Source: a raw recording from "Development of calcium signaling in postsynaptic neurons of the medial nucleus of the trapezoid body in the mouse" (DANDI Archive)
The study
The authors image calcium in brainstem slices from mice aged one day to three weeks, spanning hearing onset at about day 12, while giving transmitter receptor agonists or trains of electrical stimuli. MNTB neurons are glycinergic, each driven by a giant glutamatergic synapse, the calyx of Held.

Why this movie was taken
It is one of many recordings made to compare calcium signalling across ages, here electrical stimulation at 100 Hz at postnatal day 7; the same session lists 10 and 50 Hz. It was not chosen for what it shows. Widefield GCaMP fluorescence (brighter as calcium rises). Left: fluorescence, fixed contrast, no bleaching correction. Right: dF/F against each pixel's running 40 s median after removing a linear trend, so slow or sustained changes are suppressed; black -3.3%, dark grey none, white +9.8%. Paired light and dark edges suggest movement; horizontal bands or uniform shifts may be optical. No motion correction. Every second raw frame from 31-223 of 240, pixels binned 4x4: 97 frames, about 2 s apart, 0 to 192.3 s of the clip, so brief events may be missed. Stimulus times, train length and scale are not recorded; the view may be rotated or mirrored.

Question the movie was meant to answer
Does calcium change in MNTB cells during 100 Hz stimulation at this age, and if so, in which cells, when and for how long?

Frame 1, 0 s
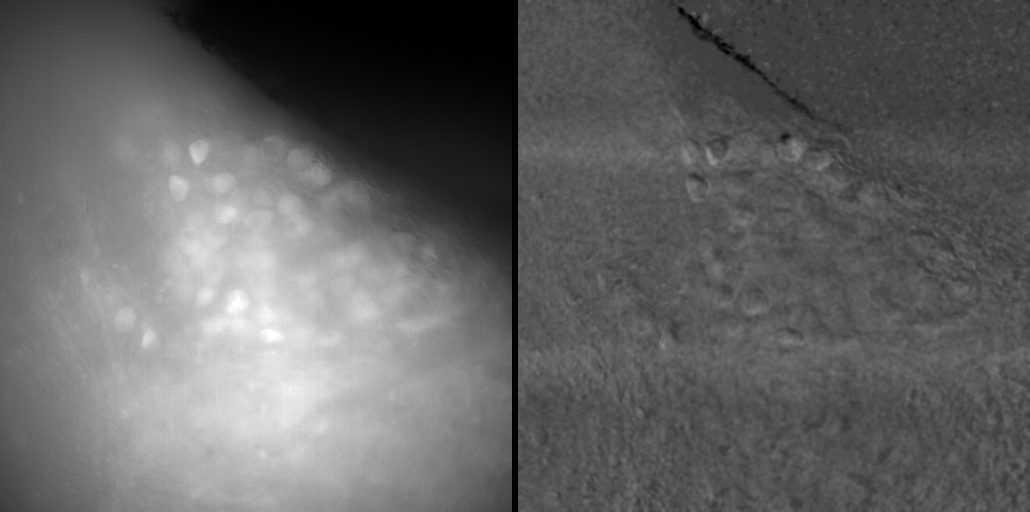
The principal neurons of the MNTB sit here in a brainstem slice from a week-old mouse, packed as rounded GCaMP-bearing cell bodies near the tissue edge, with the dark bath beyond. Haze between them probably comes from out-of-focus cells and processes. From other work, each neuron by this age usually receives one large calyx of Held, whose glutamate opens AMPA and NMDA receptors and drives spikes. Calcium can then enter through NMDA receptors and voltage-gated channels, and stores may add more, before buffers, pumps and exchangers clear it. The neuron in turn releases glycine onto its targets in the auditory brainstem.

Hearing has not begun, but in vivo the developing cochlea already sends spontaneous bursts along this pathway. A 100 Hz train asks whether the immature synapse, which tends to depress at such rates, still loads its target with calcium.

For now the neurons look mostly at rest: no soma fills uniformly with a strong dF/F rise. Several carry paired light and dark rims, indicating slight tissue displacement, and the pale patches in two cells near the edge have dark borders too, so they are weak evidence for calcium. The brighter somata may simply express more GCaMP, lie in better focus, or hold higher resting calcium.

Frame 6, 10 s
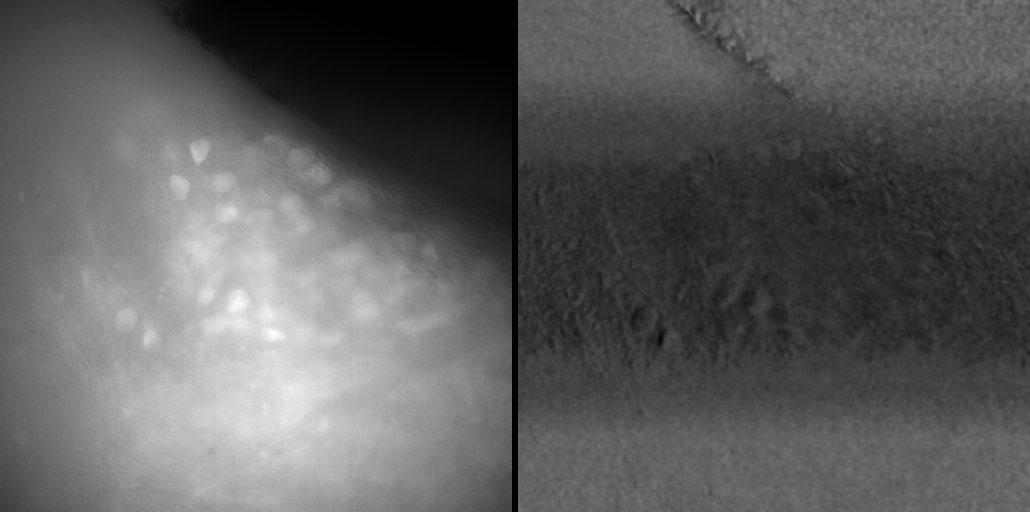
The MNTB neurons stay quiet through these ten seconds: no cell body brightens as a whole above its neighbours, and the same somata keep their relative brightness. That fits an unstimulated slice. The cochlea, which drives spontaneous bursts in vivo, is no longer connected, so calyces probably release little glutamate beyond spontaneous events, too small to load a soma with visible calcium. A train not yet delivered, or a brief response lost between samples, would look the same.

The dark dF/F band now over the nucleus is not a calcium fall, because its brightness steps run straight across tissue and cell-free bath alike and change between neighbouring frames. The pale patches near the tissue edge faded along with their rims, while paired light and dark edges strengthened around deeper somata and the two cells at the opposite flank. This supports slow tissue drift rather than calcium entry in those cells.

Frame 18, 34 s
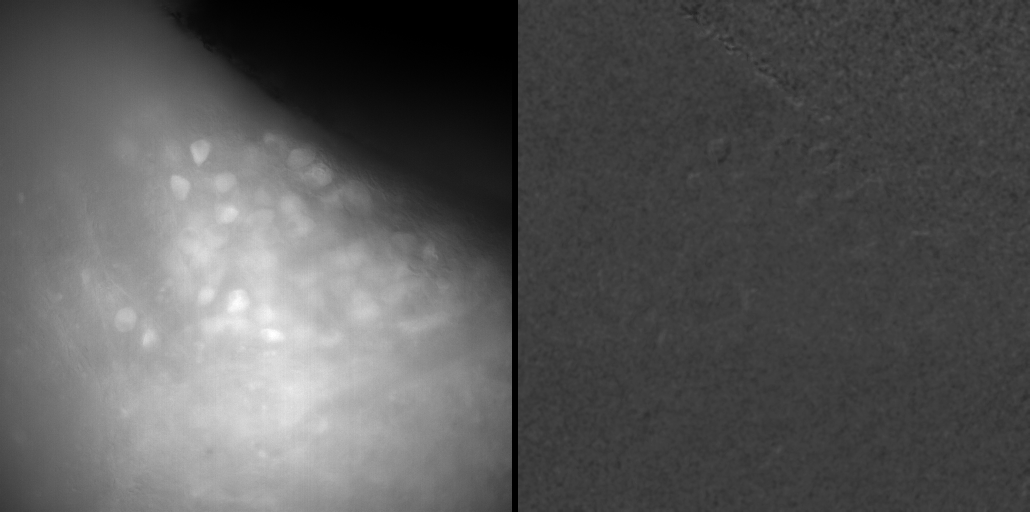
The MNTB neurons still show no calcium response: between 10 and 34 s no soma fills with a dF/F rise and then decays, and the same cells stay brightest in raw fluorescence. If a 100 Hz train had strongly loaded these neurons, somatic calcium would probably take seconds to clear through buffers, pumps and exchangers, so a large response should have spanned more than one sample. A small or very brief one could still be missed. The likeliest reading is that the calyces have not yet been driven, though a train that failed to recruit their axons would look the same.

The strongest changes, around 18 s, are paired rims on many somata and along the slice edge at once. Their polarity shifts over the next samples and they nearly vanish by 34 s, so after its first slow drift the tissue jumped slightly and resettled. The dark band faded too, while the neurons kept their resting pattern, supporting its optical origin.

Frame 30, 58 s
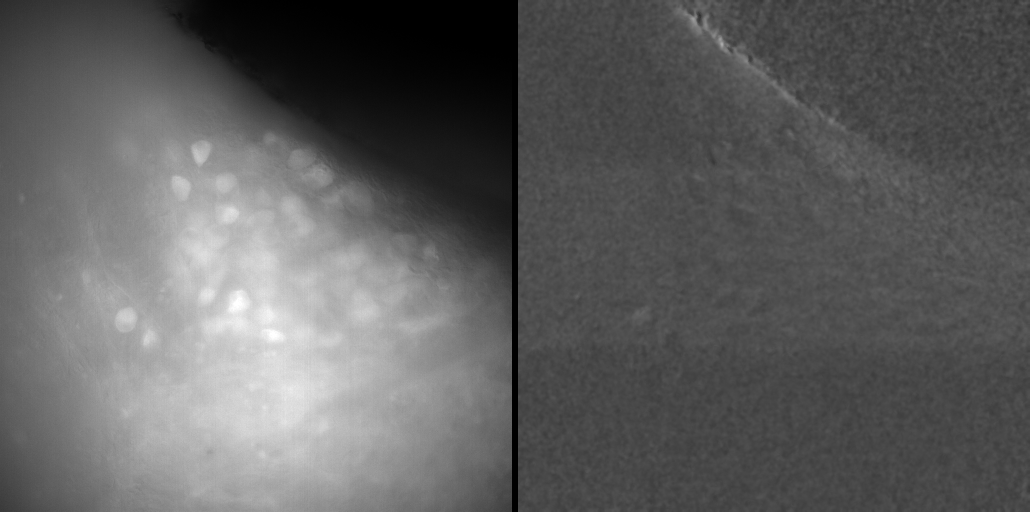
One MNTB neuron brightens slowly on its own while the rest stay at rest. The larger round neuron of the isolated pair, on the flank away from the bath, begins to rise at about 36 s and by 58 s is roughly 5% brighter than its immediate surroundings in raw fluorescence; dF/F shows this as a faint pale patch from 54 s. The whole cell body brightens, while its smaller neighbour stays level. A slow calcium rise confined to this cell is therefore possible, perhaps from spontaneous firing, weak input or release from stores. A climb over some twenty seconds is too gradual for the start of a population response to a 100 Hz train, and a small tilt or focus change at this one cell could still do the same.

No group of somata fills and decays together between 34 and 58 s. The slice edge flips from dark at 50 s to bright at 54 and 58 s, so the tissue moved slightly, and the diffuse brightening beside the edge probably reflects that, although weak calcium entry in out-of-focus cells and processes cannot be excluded. The stepped band is again optical.

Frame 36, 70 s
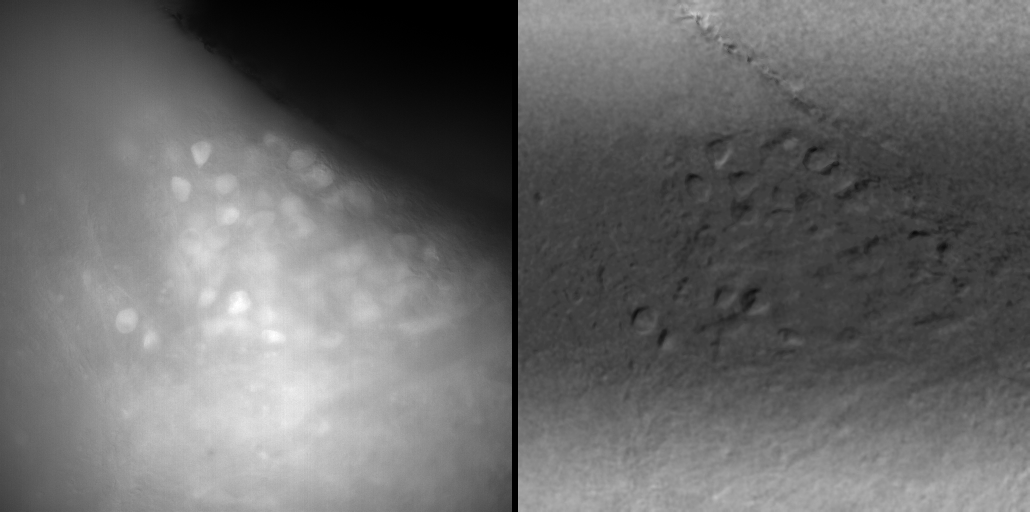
The larger neuron of the isolated pair stays bright, and no other MNTB neuron joins it. Its pale dF/F patch fades after about 64 s, but its raw fluorescence holds about 5% above its earlier level relative to its surroundings through 70 s: the running baseline has begun to catch up with a slow, sustained change. A cell that brightens as a whole and stays bright fits slowly raised calcium, or a lasting small change in its depth, better than a brief response to a train, which should rise within seconds and then clear.

By 68 to 70 s this cell carries a dark rim on one side and a light rim on the other, as do many somata across the nucleus, so the tissue has now also shifted. The haze beside the edge peaks around 62 to 64 s and fades with the movement, which weakens the idea of calcium entry into deeper processes.

The abrupt brightening on both flanks of the nucleus at 70 s spans empty bath as well as tissue, so it is optical and not a calcium wave. It could hide a small, diffuse response, but no soma stands out as filled, so there is still no sign that a train has strongly driven the calyces.

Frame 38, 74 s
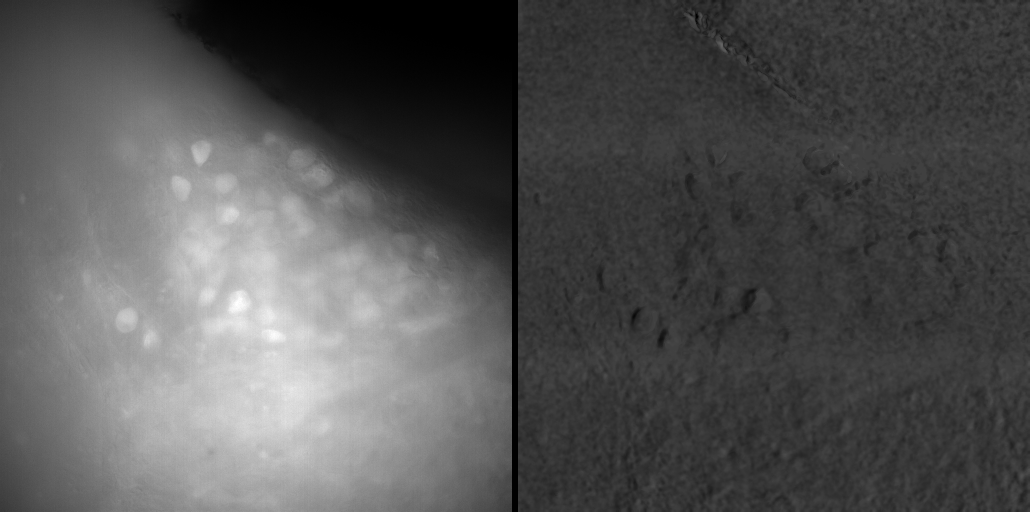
The MNTB neurons give no new calcium response. As the optical brightening over the flanks fades through 72 s and is almost gone by 74 s, no group of somata is left filled above its surroundings. I had allowed that this brightening might hide a small, diffuse response. A large calcium load would probably still be clearing four seconds later, so these frames argue against a strong one, though a weak or quickly buffered rise could have escaped.

The brightest soma at the centre of the nucleus now has a faintly pale body, but a dark crescent lies against its side. The isolated pair keeps similar crescents while rims on many other cells soften, so the tissue is probably resettling after its shift rather than this one neuron being driven by its calyx. Its resting fluorescence looks unchanged, so I would not count it as calcium entry unless it brightens further without the crescent.

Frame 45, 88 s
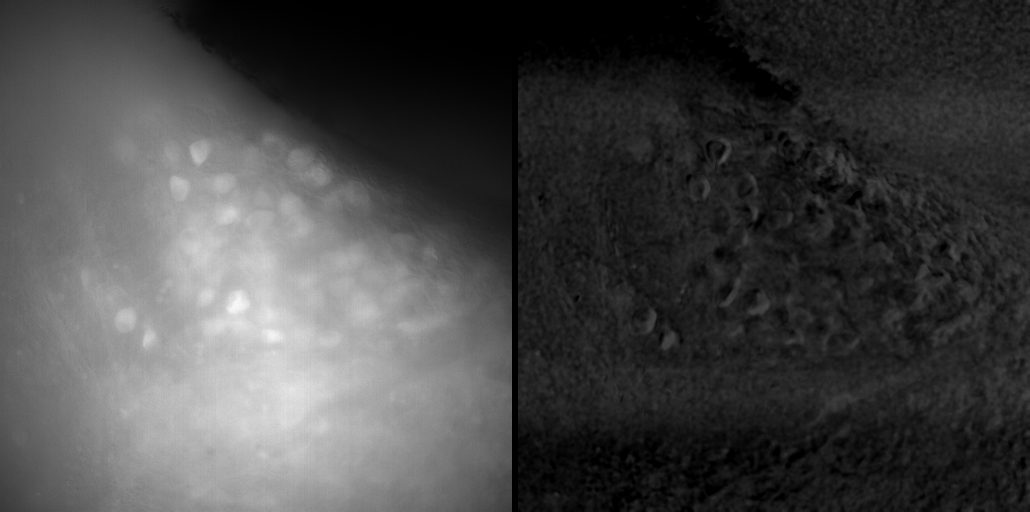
The MNTB neurons shift with the tissue again and still give no calcium response I can trust. From 76 s, paired rims sharpen on many somata and along the slice edge together, and by 86 to 88 s several cells show partial rings around darker centres. A cytoplasmic calcium rise around a GCaMP-poor nucleus could make a ring, but these are uneven and appear as faint somata on the flank beside the edge become easier to see, so the slice has probably also moved in depth.

The brightest central neuron fails the test I set: its pale body is gone by 76 s, its centre is dark at 78 to 80 s, and only a one-sided pale rim returns by 88 s. The smaller neuron of the isolated pair holds a pale patch from 84 s, but its raw outline changes too, making it only a weak candidate for calcium entry.

The flank brightening at 80 s and darkening by 84 s cross tissue and bath alike, so neither reports synaptic drive.

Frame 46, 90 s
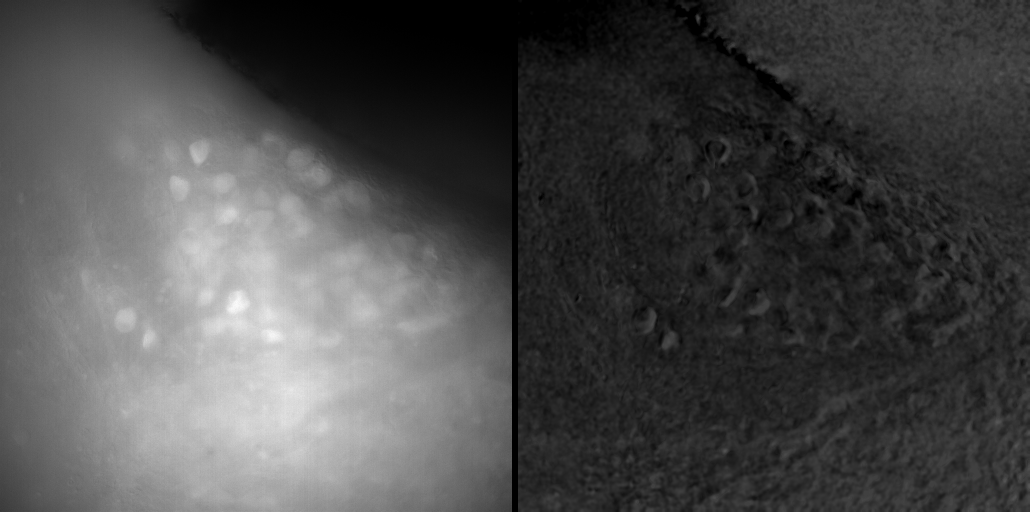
The MNTB neurons give no new calcium response between 88 and 90 s. The same somata carry the same one-sided pale rims and dark centres in both frames, and none fills. A cell newly driven by its calyx at 100 Hz should brighten across its cytoplasm as calcium enters, so rims that simply hold suggest that the slice is resting in its displaced position. The smaller neuron of the isolated pair keeps its pale patch, but it does not grow and its larger neighbour keeps a similar crescent, so displacement still explains it better than calcium entry.

The tissue on the flank away from the bath recovers from its dark dF/F within one sample, while the dark strip at the opposite end of the field also lifts over tissue and bath. That shared, abrupt change is optical, so it reports neither calcium entry nor clearance. A weak or very brief response could still be missed.

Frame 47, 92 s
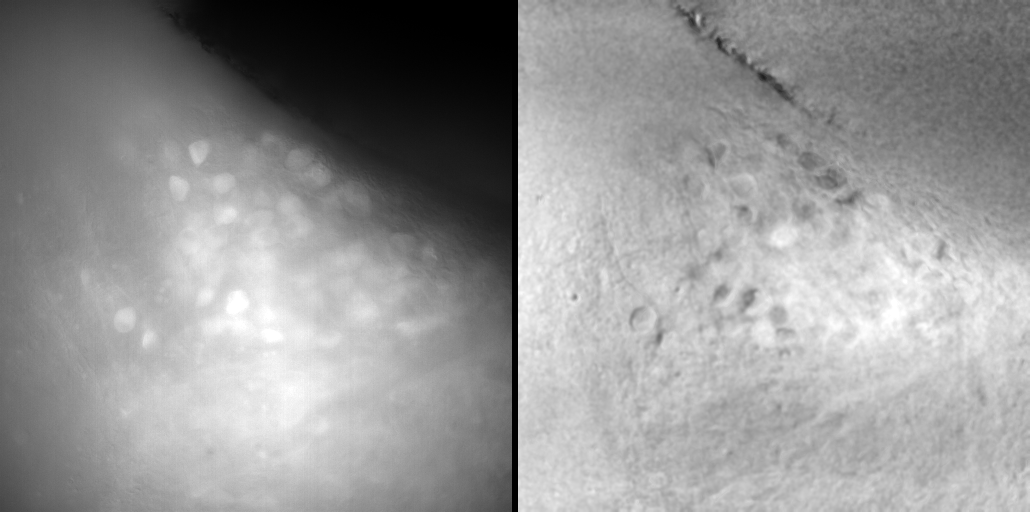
The slice now gives its first convincing calcium response, probably because the 100 Hz train has begun. Between 90 and 92 s raw fluorescence jumps by about 14% across the nucleus and by nearly as much in the tissue around it, far more than in any earlier sample. One soma in the middle of the nucleus fills evenly above this rise, reaching about 16%, and another near the cluster's deeper border stands out less distinctly. Calyces releasing glutamate probably drive these neurons to open NMDA receptors and voltage-gated calcium channels; in prehearing rodents, presynaptic bursts evoke NMDA-receptor-dependent plateau depolarizations in these cells (PMC7689866). The broad rise probably adds out-of-focus neurons, processes and stimulated axons, with glia possible if they carry the indicator. Recordings at the same age and stimulus rate from other mice rise at the same clip time, which supports a stimulus-locked response.

Recruitment looks uneven: the brightest central neuron, several neighbours and cells near the edge stay darker than their surroundings. They rose less rather than losing calcium, perhaps because their axons were not recruited or because bright resting GCaMP leaves less relative change.

The bath beside the tissue brightens by only a few percent, as light scattered from brighter tissue would make it, though a small optical share cannot be excluded.

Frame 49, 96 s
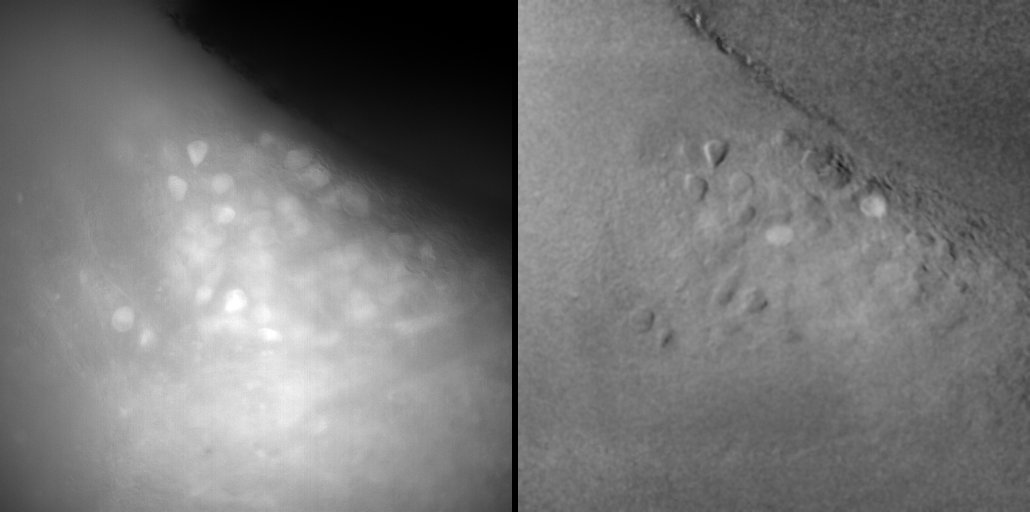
The MNTB reaches its strongest sampled calcium load at 94 s and has cleared about half of it by 96 s, supporting a real, brief response. At 94 s raw fluorescence is about 16% above its level before the response across the nucleus and 21% in the middle soma. A second neuron near the slice edge fills clearly, blurred somata on the side away from the bath and at the deeper border stand out, and bright diffuse patches spread toward the flank beside the edge. Tissue outside the nucleus already declines from its 92 s level, so the cell-rich nucleus peaks later than its surroundings.

By 96 s the middle soma and the haze around it have fallen in step, each to roughly half its peak. Calyceal drive has therefore probably stopped or depressed, letting buffers, pumps and exchangers outpace entry. The edge neuron fades more slowly than its surroundings and now stands out most sharply, perhaps because it holds a larger load or clears it less quickly.

The brightest central neuron and isolated pair rise no more than the tissue around them, so recruitment looks uneven, although out-of-focus light could mask weak responses.

The whole slice also shifts sideways between 92 and 94 s, by about a tenth of a soma's width. Activity can make cells in slices swell (PMC3585794), so the train may have caused this shift, but that is a guess; the one-sided rims at 96 s come from it.

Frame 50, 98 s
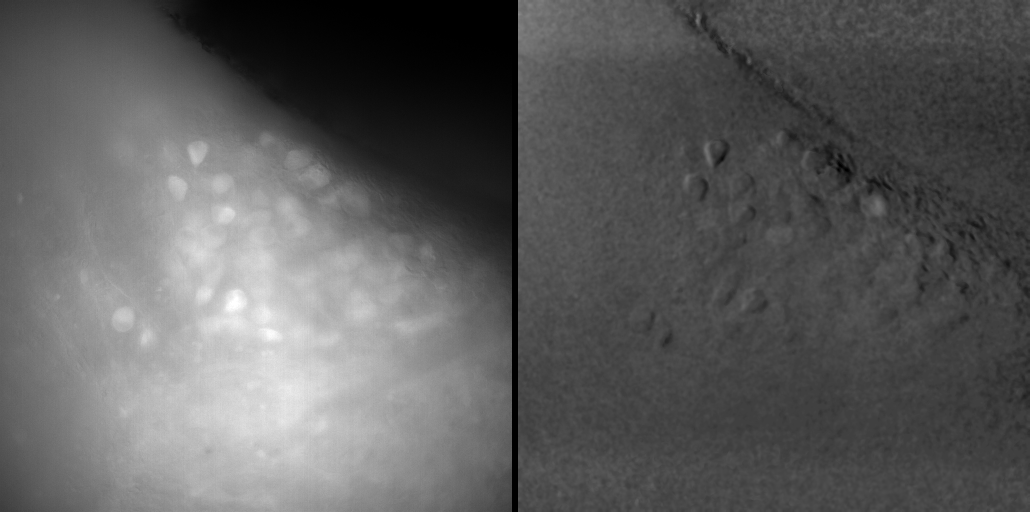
The MNTB neurons now clear most of their remaining calcium, completing the rise and fall expected of a real response. The middle soma, evenly filled at 96 s, keeps only about a tenth of its peak rise and a faint excess over its surroundings, and the haze between cells has fallen just as far. Buffers, pumps and exchangers have probably outpaced entry since the calyceal drive ended or weakened, so the visible response in the middle soma lasts about six seconds from its first sampled rise at 92 s. GCaMP's own slow unbinding may stretch that figure.

The neuron near the slice edge also fades but stays more distinct, still holding about two thirds of its greatest excess over its surroundings. It may have taken on more calcium or be extruding it more slowly, but its remaining signal is lopsided and lies beside the moving edge, so displacement may add to it.

The broad darkening of dF/F since 96 s is mainly the widespread rise decaying, not calcium falling below rest: raw fluorescence across the tissue is still slightly above its level before the response. The neurons that did not stand out keep only rims left by the slice's displaced position.

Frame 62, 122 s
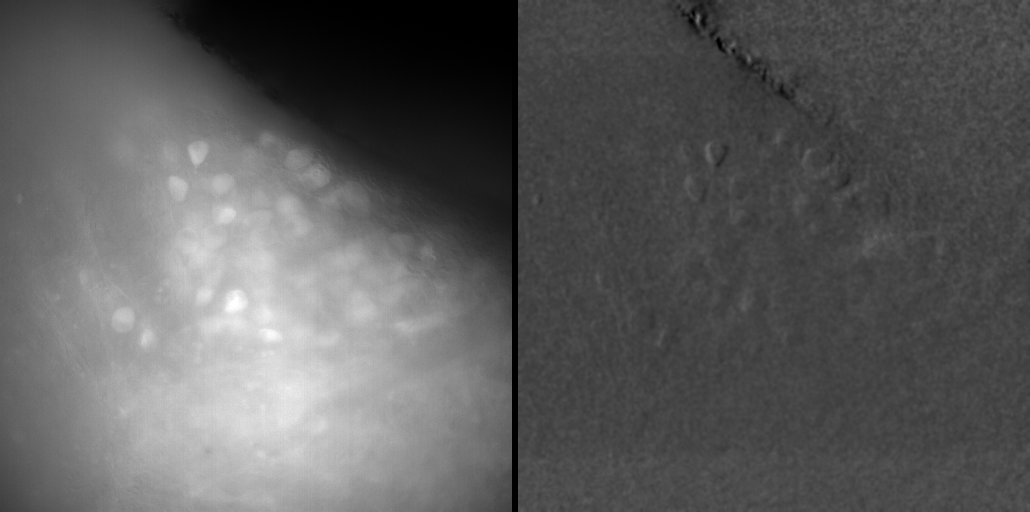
The responding MNTB neurons return to rest and stay there, so the calcium load was transient. By 102 s the middle soma is at most barely paler than its surroundings and the neuron near the slice edge hardly stands out. Both have lost nearly all of the excess by 110 s, which puts most clearance within about ten seconds of onset. Buffers, pumps and exchangers have probably restored resting calcium, although a small sustained rise would be suppressed in dF/F.

No soma refills through 122 s, so there is no sign of a second effective train; a weak or very brief response could be missed. The slice stays near the position it took during the response: faint rims at 106 s nearly vanish by 110 to 114 s, then return slightly as its edge turns from light to dark.

A pale haze appears near that edge from about 120 s and is close to 1% above its surroundings at 122 s. It grows while the tissue holds its sideways position, so sideways movement does not explain it; a weak, slow calcium rise in out-of-focus neurons or processes is possible, and so is a small depth change. The broad dark bands at 114 s cross tissue and bath and are optical.

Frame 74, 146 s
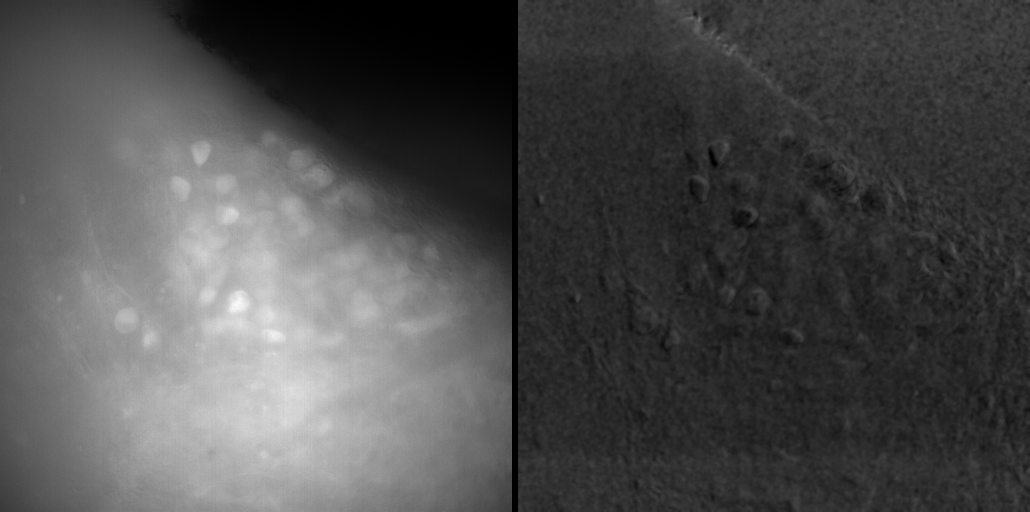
The MNTB neurons show no clear second calcium response; instead, the tissue carries them back toward the position they held before the response. The slice slides back sideways mainly between 126 and 132 s, then shifts by less from 134 to 146 s, and the bright somata, including the isolated pair, move together and keep their relative brightness. The pale crescents at 138 s lie on the same side of many cells, as a shared displacement predicts, whereas calyceal drive should fill cell bodies. The flat grey around them reflects the running median changing over, not silenced neurons.

The haze beside the edge strengthens at 126 s and persists at 130 s after most rims have faded. In raw fluorescence it reaches about 1.5% above its surroundings near 132 s and is still raised at 146 s. A modest, sustained calcium rise in out-of-focus neurons or processes is possible, perhaps spontaneous, though a depth shift remains plausible.

By 146 s several somata look dark, but they carry rims and the darkening extends into the bath, so movement and optics explain this better than calcium falling below rest.

